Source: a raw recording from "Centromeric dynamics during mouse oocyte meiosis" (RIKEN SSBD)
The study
A collection of confocal time-lapses of mouse oocytes in meiosis, on SUMO, PIAS SUMO ligases, Sgo2 and PP2A at centromeres, and on centromeric cohesion.

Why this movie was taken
It is one of several recordings of Sgo2+/+ oocytes expressing mNeonGreen-PIAS1(dn)-CENP-C. PIAS1(dn) is the dominant-negative C350S form of the SUMO ligase; CENP-C targets it to kinetochores. Other recordings show mNeonGreen-CENP-C without PIAS1(dn), probably as the control. Left panel: green is the fusion, magenta is H2B-mCherry (chromosomes), as a maximum projection of 21 planes 1.2 µm apart, so depth is lost and objects can overlap. Right panel: transmitted light, middle plane only. Field 30 µm wide. 299 frames about 1.81 min apart, 0 to 538.6 min; the meiotic stage at time 0 is not recorded. 82 frames are missing and black. Jumps of the whole field are probably microscope re-centring. Images are smoothed with fixed contrast; bleaching is uncorrected, so green dimming need not mean loss of protein. Nobody chose this recording for what it shows.

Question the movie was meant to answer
With dominant-negative PIAS1 targeted to kinetochores, how do chromosomes and their kinetochore signals behave over time in meiosis?

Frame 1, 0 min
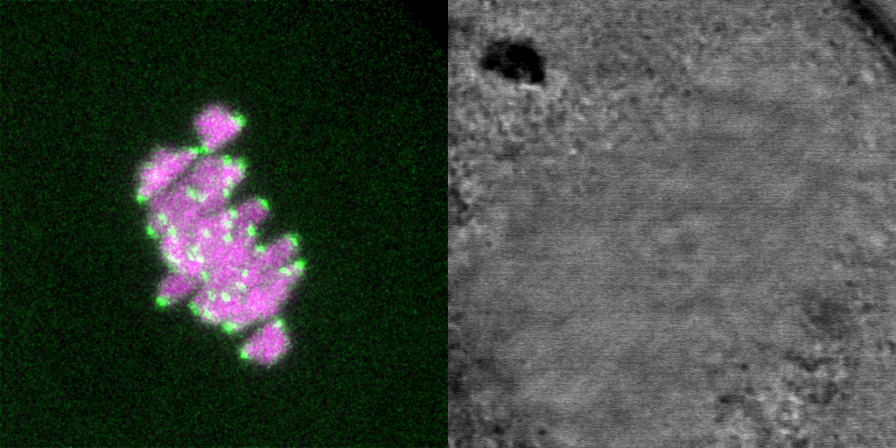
This is a mouse oocyte in meiosis, its chromosomes condensed and gathered into a compact, uneven plate, most likely late prometaphase or metaphase I. H2B-mCherry marks thick bodies, and several at the edge carry mNeonGreen-PIAS1(dn)-CENP-C at opposite ends, as expected of bivalents: paired homologues held by crossovers and arm cohesin, each homologue's two sister kinetochores acting as one. Many signals sit on the plate's two faces, suggesting homologues pulled toward opposite poles, but projection hides others and prevents a reliable count. Two bodies at the plate's ends stand slightly apart, so alignment may be incomplete. In transmitted light, a smooth, granule-poor zone surrounds the chromosomes, probably the spindle excluding organelles; the cell edge lies nearby.

Normally, once the spindle checkpoint is satisfied, APC/C activates separase, which cleaves Rec8 cohesin along the arms and frees homologues. Sgo2 recruits PP2A to keep centromeric Rec8 dephosphorylated and uncleaved, holding sisters together until meiosis II. PIAS1 is a SUMO ligase, and CENP-C places its catalytically dead form at kinetochores, where it presumably competes with local SUMOylation. The experiment asks whether chromosomes then align, separate and keep sisters paired. The fusion is clearly at kinetochores, but this frame cannot show whether SUMOylation has fallen.

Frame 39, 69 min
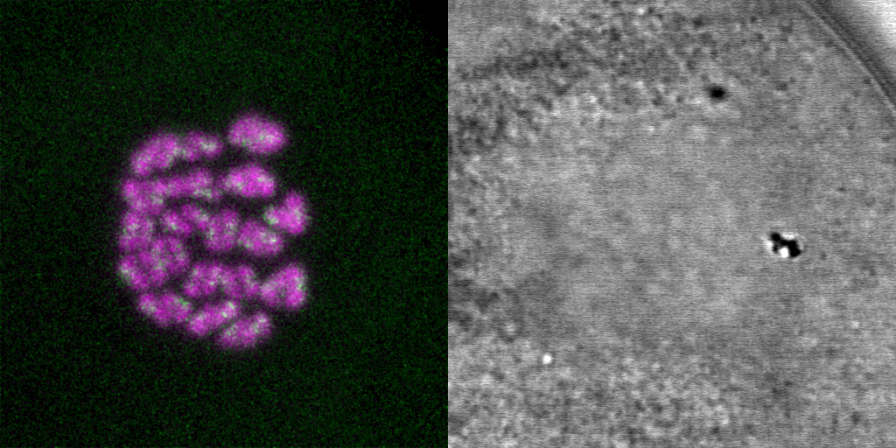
The spindle probably swings toward the viewing axis here, turning the chromosome plate from edge-on to nearly face-on, and homologues may be starting to part along the line of sight. At 45 min, the bivalents still form a narrow plate with kinetochore signals on both faces. By 58 min, they look shorter and are fanned out, many still tipped by mNeonGreen-PIAS1(dn)-CENP-C. At 69 min, they form a broad array of about twenty short bodies, with fainter, patchy signals inside their outlines. Seen end-on, a mouse oocyte's 20 bivalents would look like this, their two ends overlapping in projection.

Many of the bodies are now two-lobed, whereas bivalents of another oocyte in this series, seen end-on in metaphase I, are single rounded bodies around a central kinetochore signal. That favours early anaphase I along the line of sight, superimposing two sets of dyads, over a plate that has merely tilted or loosened, but does not settle it. The fusion dims, but H2B-mCherry dims with it, so tilt and depth probably explain most of the loss. The granule-poor zone around the chromosomes persists, suggesting the spindle remains.

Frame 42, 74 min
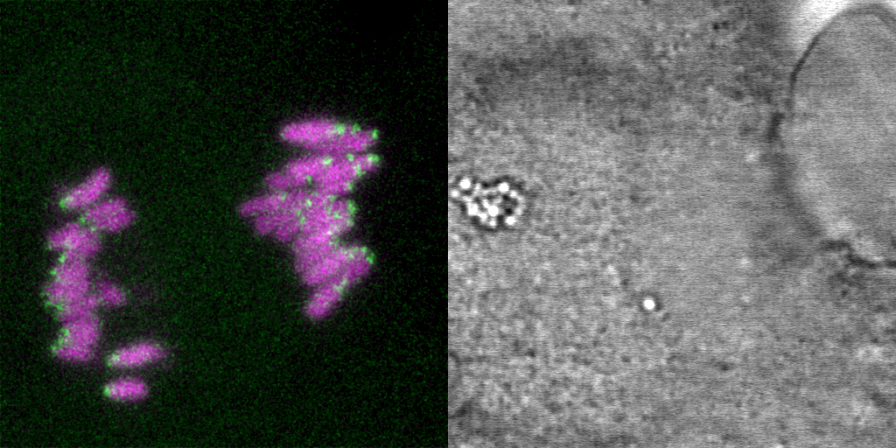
The oocyte carries out anaphase I: homologues part and travel to opposite poles. At 69 min the chromosomes are still seen nearly end-on. By 72 min two sets of rods, their centres about 10 µm apart, overlap at their margins, most tipped by mNeonGreen-PIAS1(dn)-CENP-C on their outward ends, and by 74 min the sets are about 16 µm apart with a wide gap between them. The leading kinetochores and trailing arms fit telocentric mouse chromosomes being pulled poleward, probably after separase cut arm Rec8. The spindle axis also seems to swing back toward the image plane, so this apparent speed mixes separation with rotation, and parting probably began unseen along the line of sight by about 70 min.

The sharp kinetochore spots make tilt or depth a likelier cause of the earlier dimming than lasting loss. Two rods sit at the edge of the set that stays deeper in the oocyte, slightly behind it and still led by their kinetochores; tilt alone could place them there. Sister cohesion cannot be judged in these crowded sets. The other set overlaps a smooth, rounded bulge, probably the forming first polar body.

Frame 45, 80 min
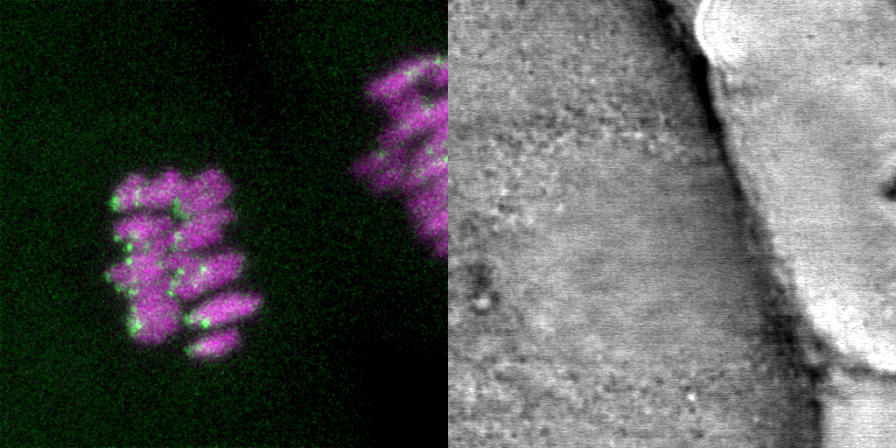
The oocyte holds its homologues as two separate sets and appears to be moving one toward the first polar body. The outer set now lies beyond the dark cell edge, over the smooth bulge, and faint unbound mNeonGreen-PIAS1(dn)-CENP-C signal seems to continue around it, as expected of a cytoplasmic protrusion. The transmitted plane may lie at another depth, so entry is probable rather than proven, and finished cytokinesis is not shown. The gap between sets is similar, but the outer set is cut off after a field shift, so further separation cannot be measured.

The inner set now shows two rows of rods, both with kinetochores leading poleward, probably a disc of dyads viewed obliquely. The two rods at the set's edge at 74 min line up with the second row, so they were probably part of this disc, not laggards. No chromosome is visible in the midzone. Some rods carry two nearby kinetochore spots at one end, perhaps resolved sisters, but overlap prevents judging cohesion. The rods remain condensed.

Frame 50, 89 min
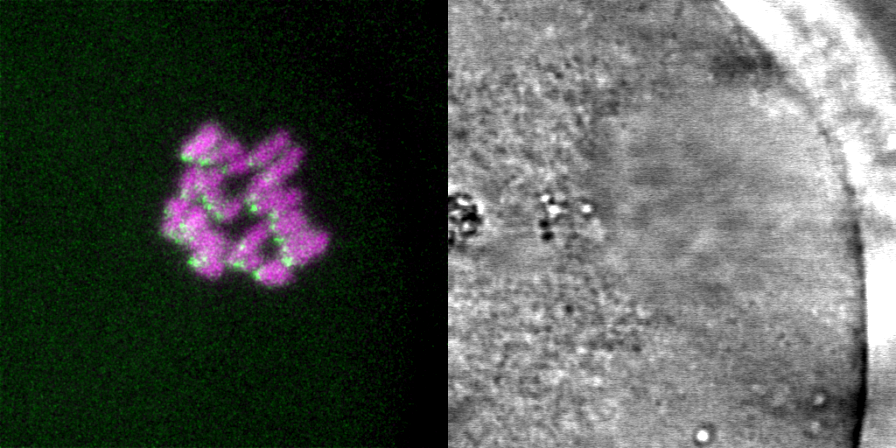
The oocyte keeps its inner set of dyads together after anaphase I, and the set now shows itself to be a ring. The two rows bow apart around a chromosome-poor centre by 87 min, and still do at 89 min, so they were probably the near and far sides of this ring, brought into view as the spindle tilts, although some real rearrangement is possible. A microtubule-filled spindle core could occupy the centre, but the spindle is unlabelled.

At 83 min the outer set still lies over the smooth compartment outside the oocyte's edge, as expected of chromosomes in the forming polar body. It then fades, leaves two faint bodies by 87 min and disappears. It has probably left the imaged volume as the cell rolls and the field shifts, so this is no evidence of degradation, nor of finished cytokinesis. By 87–89 min the transmitted plane shows only a narrow crescent that looks like space beneath the zona, probably because that plane no longer cuts the polar body.

The remaining rods stay condensed, with mNeonGreen-PIAS1(dn)-CENP-C sharp at their poleward ends. No single chromatids scatter from the ring, but overlap still prevents judging sister cohesion.

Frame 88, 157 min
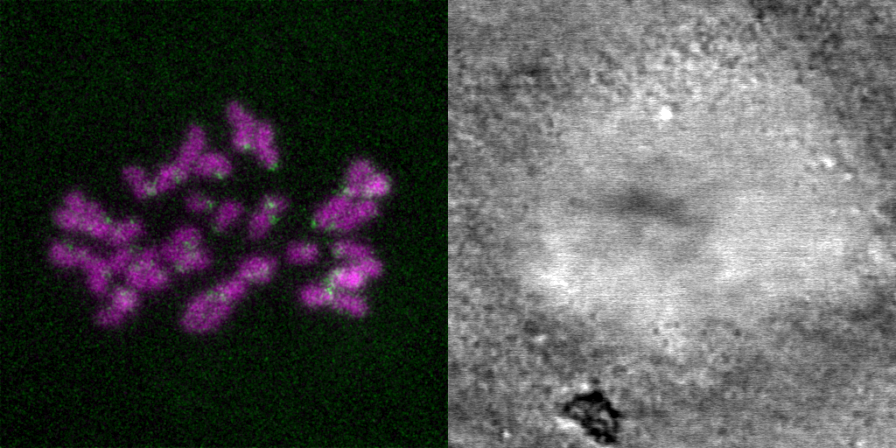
The oocyte goes from anaphase I into meiosis II without decondensing its chromosomes, probably entering prometaphase II. The ring closes into a compact mass by 112 min, through clustering, tilt or both. The mass loosens at 134 min and extends arms outward at 146 min, then its chromosomes scatter across about 23 µm by 157 min. This late, rapid spread within a granule-poor zone suggests that microtubules of a reforming spindle are pulling the chromosomes apart, although the spindle is unlabelled.

Several bodies have two arms pointing apart, with mNeonGreen-PIAS1(dn)-CENP-C near their junction. This fits telocentric sisters that have lost arm cohesion but remain joined at centromeres, presumably by Rec8 protected by Sgo2–PP2A. The small isolated bodies could be end-on dyads or prematurely separated chromatids, so the scatter alone does not prove cohesion failure. Kinetochore signals are weaker, but depth and bleaching could explain that as well as loss.

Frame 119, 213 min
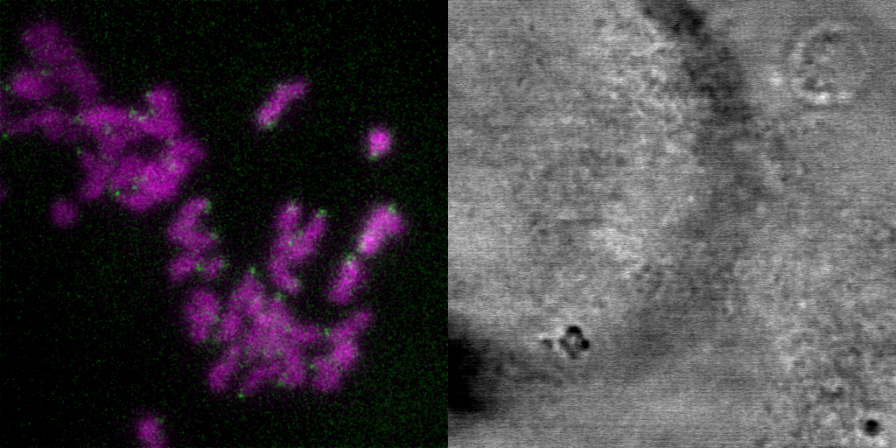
The oocyte does not settle its chromosomes onto a metaphase II plate, and at least some dyads have probably come apart into single chromatids. Isolated rods with mNeonGreen-PIAS1(dn)-CENP-C at just one end, as expected of telocentric chromatids without a sister, are already present at 161–168 min. Two of them lie side by side with neighbouring kinetochores at 163–164 min and stand about 3 µm apart by 168 min, perhaps parting sisters, perhaps chance neighbours.

From about 174 min a second, dimmer group slides into view. It keeps together over a rounded, granular body bounded by a dark cleft, so it is probably the first polar body's set, and its spread should not be counted as oocyte scatter. The oocyte's own chromosomes loosen into many small bodies around 204 min and crowd again by 213 min. Spindle forces apparently still move them but cannot balance: separated sisters cannot hold stable tension toward opposite poles.

In oocytes without Sgo2, homologues segregate in meiosis I, but sisters then fall apart and form no tension-bearing attachments in meiosis II (PMC5612927). Sgo2–PP2A protection may have failed here too, but this movie shows neither that nor reduced SUMOylation. V-shaped bodies at 213 min may be intact dyads.

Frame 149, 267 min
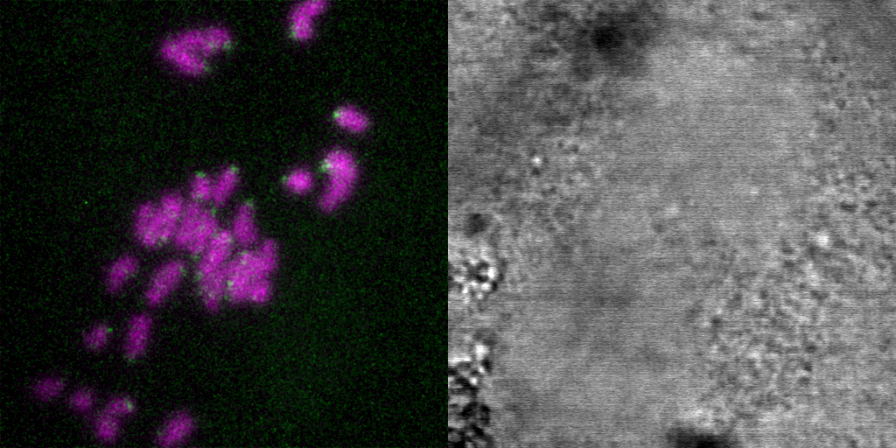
The oocyte holds a central cluster on what is probably a bipolar meiosis II spindle, but isolated chromosomes lie far out on both sides of it. By 249 and 258 min many rods run roughly parallel, as if pulled along a common axis. By 267 min the cluster sits in an elongated granule-poor zone, with some six bodies strewn one way and eight the other. Several carry mNeonGreen-PIAS1(dn)-CENP-C at just one end, strengthening the case for single chromatids, which cannot biorient and so drift between poles. Intact dyads that have failed to congress remain possible, and the cluster may still contain paired sisters. This is unlikely to be orderly anaphase II: no stable plate preceded it and no two sets separate.

The group over the probable polar body keeps its ring-like clump until it leaves view by about 242 min. It hardly rearranges while the oocyte's chromosomes keep regrouping, as expected if only the oocyte's set lies on an active spindle.

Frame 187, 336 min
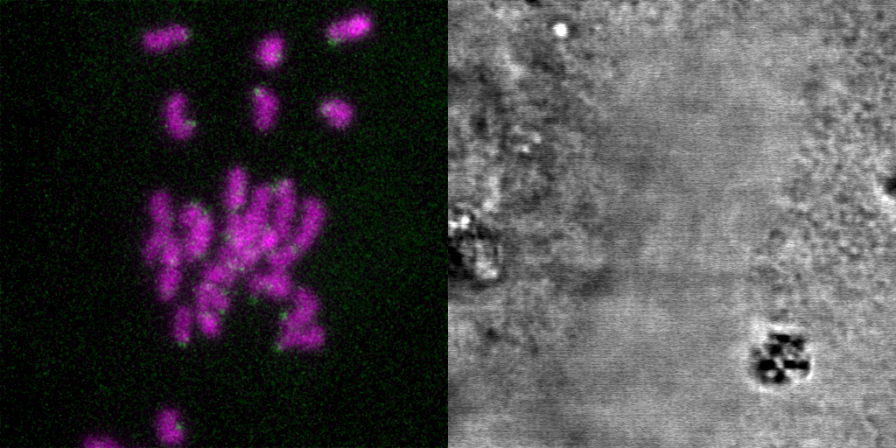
The oocyte stays in meiosis II with its chromosomes unaligned, and the outlying ones now appear to be held around a spindle pole. At 291 min, the rod nearest the cluster has its mNeonGreen-PIAS1(dn)-CENP-C spot facing away from the cluster, while rods farther out have theirs facing back. By 336 min, most of the six outlying bodies have their kinetochores turned roughly toward a shared centre, arms outward. Attachment to one pole would explain this, as expected of chromatids without a sister to pull the other way, so my earlier "drift between poles" was probably too loose.

When both ends of the spindle are in view, at 293 and 322 min, roughly 25 to 30 bodies can be told apart, more than the 20 dyads a mouse oocyte should keep after meiosis I. Some sisters have therefore probably parted, although overlap and splayed dyad arms make the count rough and some dyads may remain.

The central cluster loosens at 302 and 325 min and regathers in between, many of its rods parallel to the spindle's probable axis, so forces continue without producing a tight plate. Chromosomes remain condensed, and no anaphase II occurs. That fits the normal metaphase II arrest of an unfertilised oocyte, so it need not be a checkpoint response. Fewer bodies at the opposite end at 336 min may reflect field shift.

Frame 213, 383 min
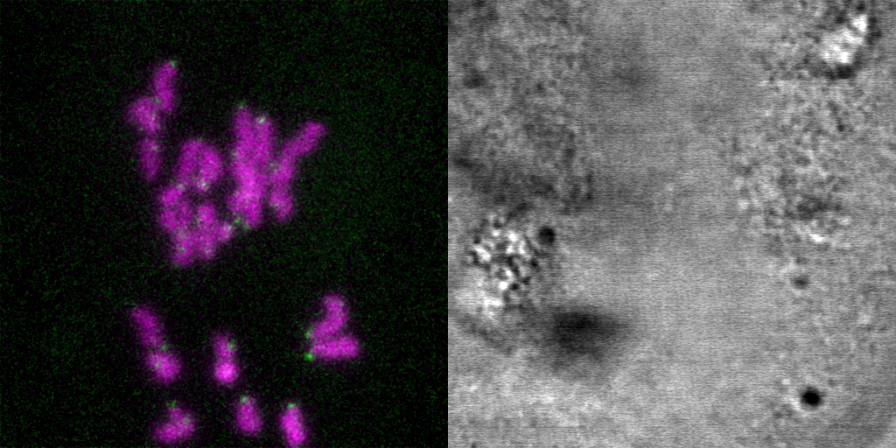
The oocyte still cannot hold its chromosomes on a metaphase II plate, and some of them shift between the central cluster and one end of the probable spindle. A small group detaches by 367 min. At 376 min several bodies lie between the cluster and the outlying chromosomes, but by 383 min that space is clear. They probably rejoined one group or the other, suggesting that attachments keep failing and re-forming. This is not orderly anaphase II, because no two matched sets separate. A field shift brings more outliers into view and probably hides those at the opposite end, supporting my earlier explanation for the lower count there.

The lowest outliers carry mNeonGreen-PIAS1(dn)-CENP-C at one end, facing the cluster, as chromatids beyond a pole might. Others resemble dyads: a V with two neighbouring kinetochore spots persists from 376 min, and some two-lobed bodies have signal near their junction. Cohesion loss may therefore be incomplete, although neighbouring single chromatids could look similar.

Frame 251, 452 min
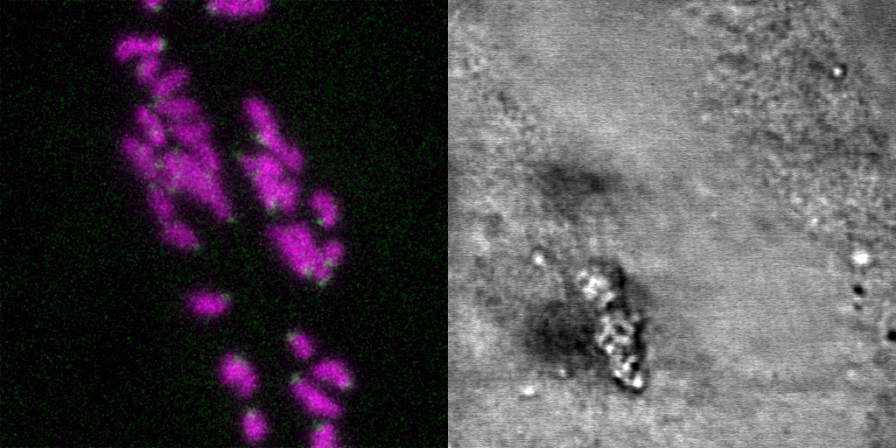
The oocyte remains in meiosis II without a plate, and its central chromosomes now part into two groups alongside the spindle's probable axis rather than across it. The cluster is still broad at 428 min, opens a clear gap by about 432–436 min, and by 452 min forms two elongated groups with a cleft between them. The cleft runs roughly toward the outliers, so this is unlikely to be anaphase II, which should send the groups apart along that axis. Chromosomes may be lying around a microtubule core, revealed by tilt, or real sideways splaying of a poorly focused spindle may separate them.

Several rods on the cluster's side nearest the outliers carry mNeonGreen-PIAS1(dn)-CENP-C facing them, consistent with pulling toward that pole. Outliers persist there and reappear at the opposite end as the field shifts, supporting the view that they had been cropped. The V is still visible at 394 min but cannot be followed confidently afterwards, so whether that possible dyad stays joined is unknown.

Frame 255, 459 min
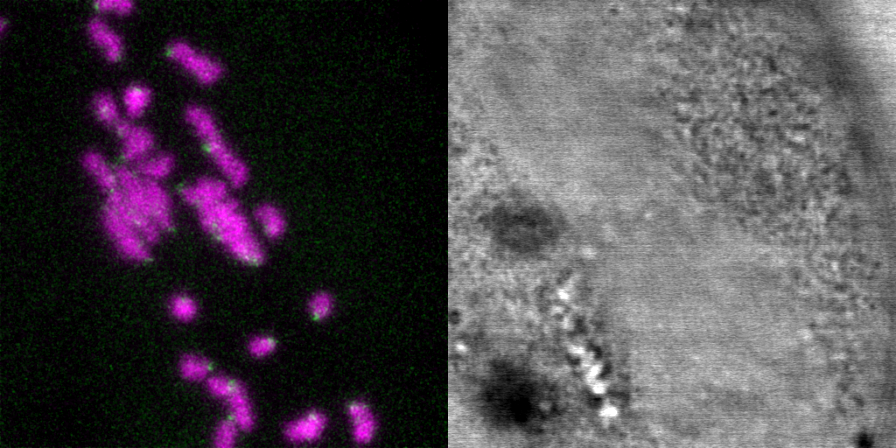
The oocyte remains in meiosis II without a plate, its chromosomes still changing places one by one. The two central groups keep their cleft, so that separation is not a brief fluctuation, but the left group crowds together and the two blocks on the right fuse by 459 min. A small body beside the lower block at 455 min probably moves about 4 µm toward the outliers by 459 min, with mNeonGreen-PIAS1(dn)-CENP-C on its leading side. That is how a chromatid attached mainly to the nearer pole would move, although a depth change could place another body there.

One long, two-armed body keeps its signal near the junction throughout, and becomes clearer as its neighbours move away. It is probably a dyad whose sisters remain joined at their centromeres, supporting incomplete cohesion loss. Its arms lie along the probable spindle axis with no resolved kinetochore pair, so biorientation is not evident; two chromatids meeting end to end remain possible.

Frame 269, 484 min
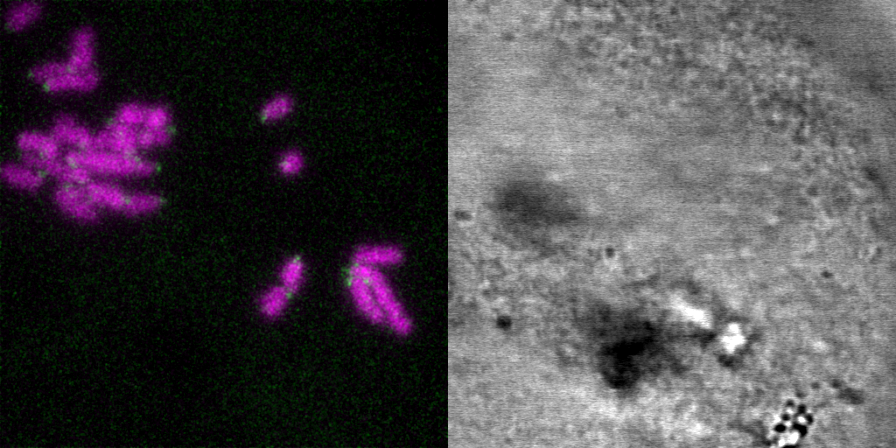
The oocyte stays in meiosis II without a plate, but its two central groups rejoin. The cleft persists at 463 min, narrows by 468 min and is gone by 472 min, so it was a lasting but reversible state; regathering by spindle forces or tilt could explain its closure. The spindle and outliers turn together with the cell edge and cytoplasm, so the whole cell is probably rolling.

By 484 min, several parallel rods carry mNeonGreen-PIAS1(dn)-CENP-C at tips facing the outliers. The farthest outliers gather their kinetochores at a corner facing the cluster, arms splayed outward. Both sets therefore seem drawn toward a pole between them, strengthening the case for one-pole attachment.

Two small outliers probably meet with signal between them at 481 min and lie about 4 µm apart by 484 min. Such encounters can mimic a dyad. The long two-armed body runs into the cluster by 472 min, so its cohesion remains untested.

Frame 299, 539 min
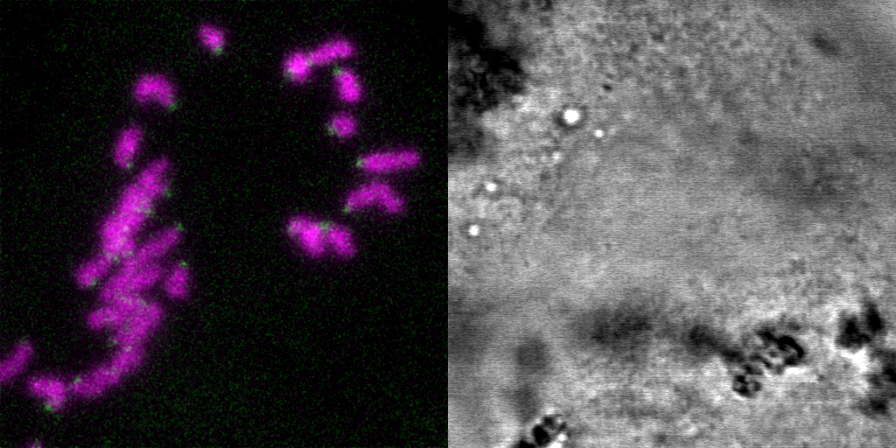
The oocyte ends the recording still in meiosis II, with no lasting plate, and its chromosomes arranged around what is probably one spindle pole. One body at the cluster's edge at 493 min probably detaches and lies about 5 µm away, toward the outliers, by 511 min. From 521 min the cluster stretches sideways, and by 539 min it forms a column facing an arc of outliers across a granule-poor space. Many visible mNeonGreen-PIAS1(dn)-CENP-C spots on both sides face that space.

This strengthens the case for one-pole attachment and argues against anaphase II, in which kinetochores would lead the sets away from each other. The column could pass for a plate, but its exposed kinetochores mostly face one way; tilt may contribute to its shape.

Many rods with one-ended signals fit premature sister separation, although V-shaped bodies leave some dyads possible. Two other PIAS1(dn) oocytes that divide also end with scattered chromosomes off any plate, many of them one-ended rods in at least one, so this is not peculiar to this cell. Whether PIAS1(dn) caused it, through Sgo2–PP2A or otherwise, stays open: two control oocytes examined never leave meiosis I in their recordings, so they offer no meiosis II comparison.

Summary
In meiosis I, spindle forces pull homologues toward opposite poles while crossovers and cohesin hold them together; separase then frees the arms. At 0 min this oocyte holds a compact plate of bivalents, with mNeonGreen-PIAS1(dn)-CENP-C at kinetochores on both faces. It enters anaphase I by about 70–72 min, kinetochores leading, and the two sets lie about 16–18 µm apart at 74–80 min. One set probably enters the polar body, although cytokinesis is not shown. The inner set appears as a ring at 87–89 min and a compact mass at 112 min, without decondensing.

The set loosens from 134 min, and its chromosomes are widely scattered by 157 min. From about 161–168 min isolated rods appear, many with one-ended kinetochore signals, probably single chromatids. A separate group seen from about 174 to 240 min, keeping together over a rounded body, is probably the polar body's set. Until 539 min the oocyte keeps condensed chromosomes in a central cluster and outlying groups, repeatedly rearranged, without a lasting metaphase II plate or orderly anaphase II.

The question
The movie answers this partly. With PIAS1(dn) at kinetochores, homologues gather on a plate and separate in anaphase I (0 and 72–80 min), but meiosis II chromosomes do not align stably (267, 452 and 539 min). One-ended signals on many isolated rods, and roughly 25–30 distinguishable bodies at 293–322 min where 20 dyads are expected, suggest that at least some sisters part prematurely; two-armed and V-shaped bodies suggest some dyads persist. Losing Sgo2 has a similar outcome: homologues segregate, then sisters fall apart and cannot form tension-bearing attachments in meiosis II (PMC5612927). The fusion marks kinetochores sharply in meiosis I and more weakly later, but H2B-mCherry also dims as the set scatters, so bleaching and depth prevent reading this as loss of protein. Two other PIAS1(dn) oocytes also divide and then scatter their chromosomes, while a third stays in meiosis I. Two control oocytes examined stay in meiosis I throughout, so meiosis II has no control here; without that, or SUMO, Sgo2, PP2A or Rec8 markers, cause cannot be established.

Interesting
First, chromosomes on both sides of a granule-poor space turn many kinetochores toward it, clearest at 539 min and suggested at 336 and 484 min. Chromatids may surround one spindle pole, attached only to it; another PIAS1(dn) oocyte shows rods around a similar centre. I am moderately confident; tubulin and pole markers, with cold-stable microtubule staining, would test this.

Second, the inner set stays together at 89 min, and probably at 112 min, before scattering. Weakened centromeric cohesion may give way only when a meiosis II spindle pulls, or sisters already parted at anaphase I may simply stay crowded. Confidence is low, because crowding hides sister pairs. Tracking kinetochore pairs in 3D, with Rec8 staining and nocodazole added after anaphase I, would help.

Third, the central cluster opens a cleft from about 432–436 min, wide by 452 min, and closes it by 472 min, roughly along the probable spindle axis. Chromosomes may lie around a microtubule core, or the spindle may splay and refocus. Confidence is low, because tilt could mimic both; 3D tubulin imaging would distinguish them.

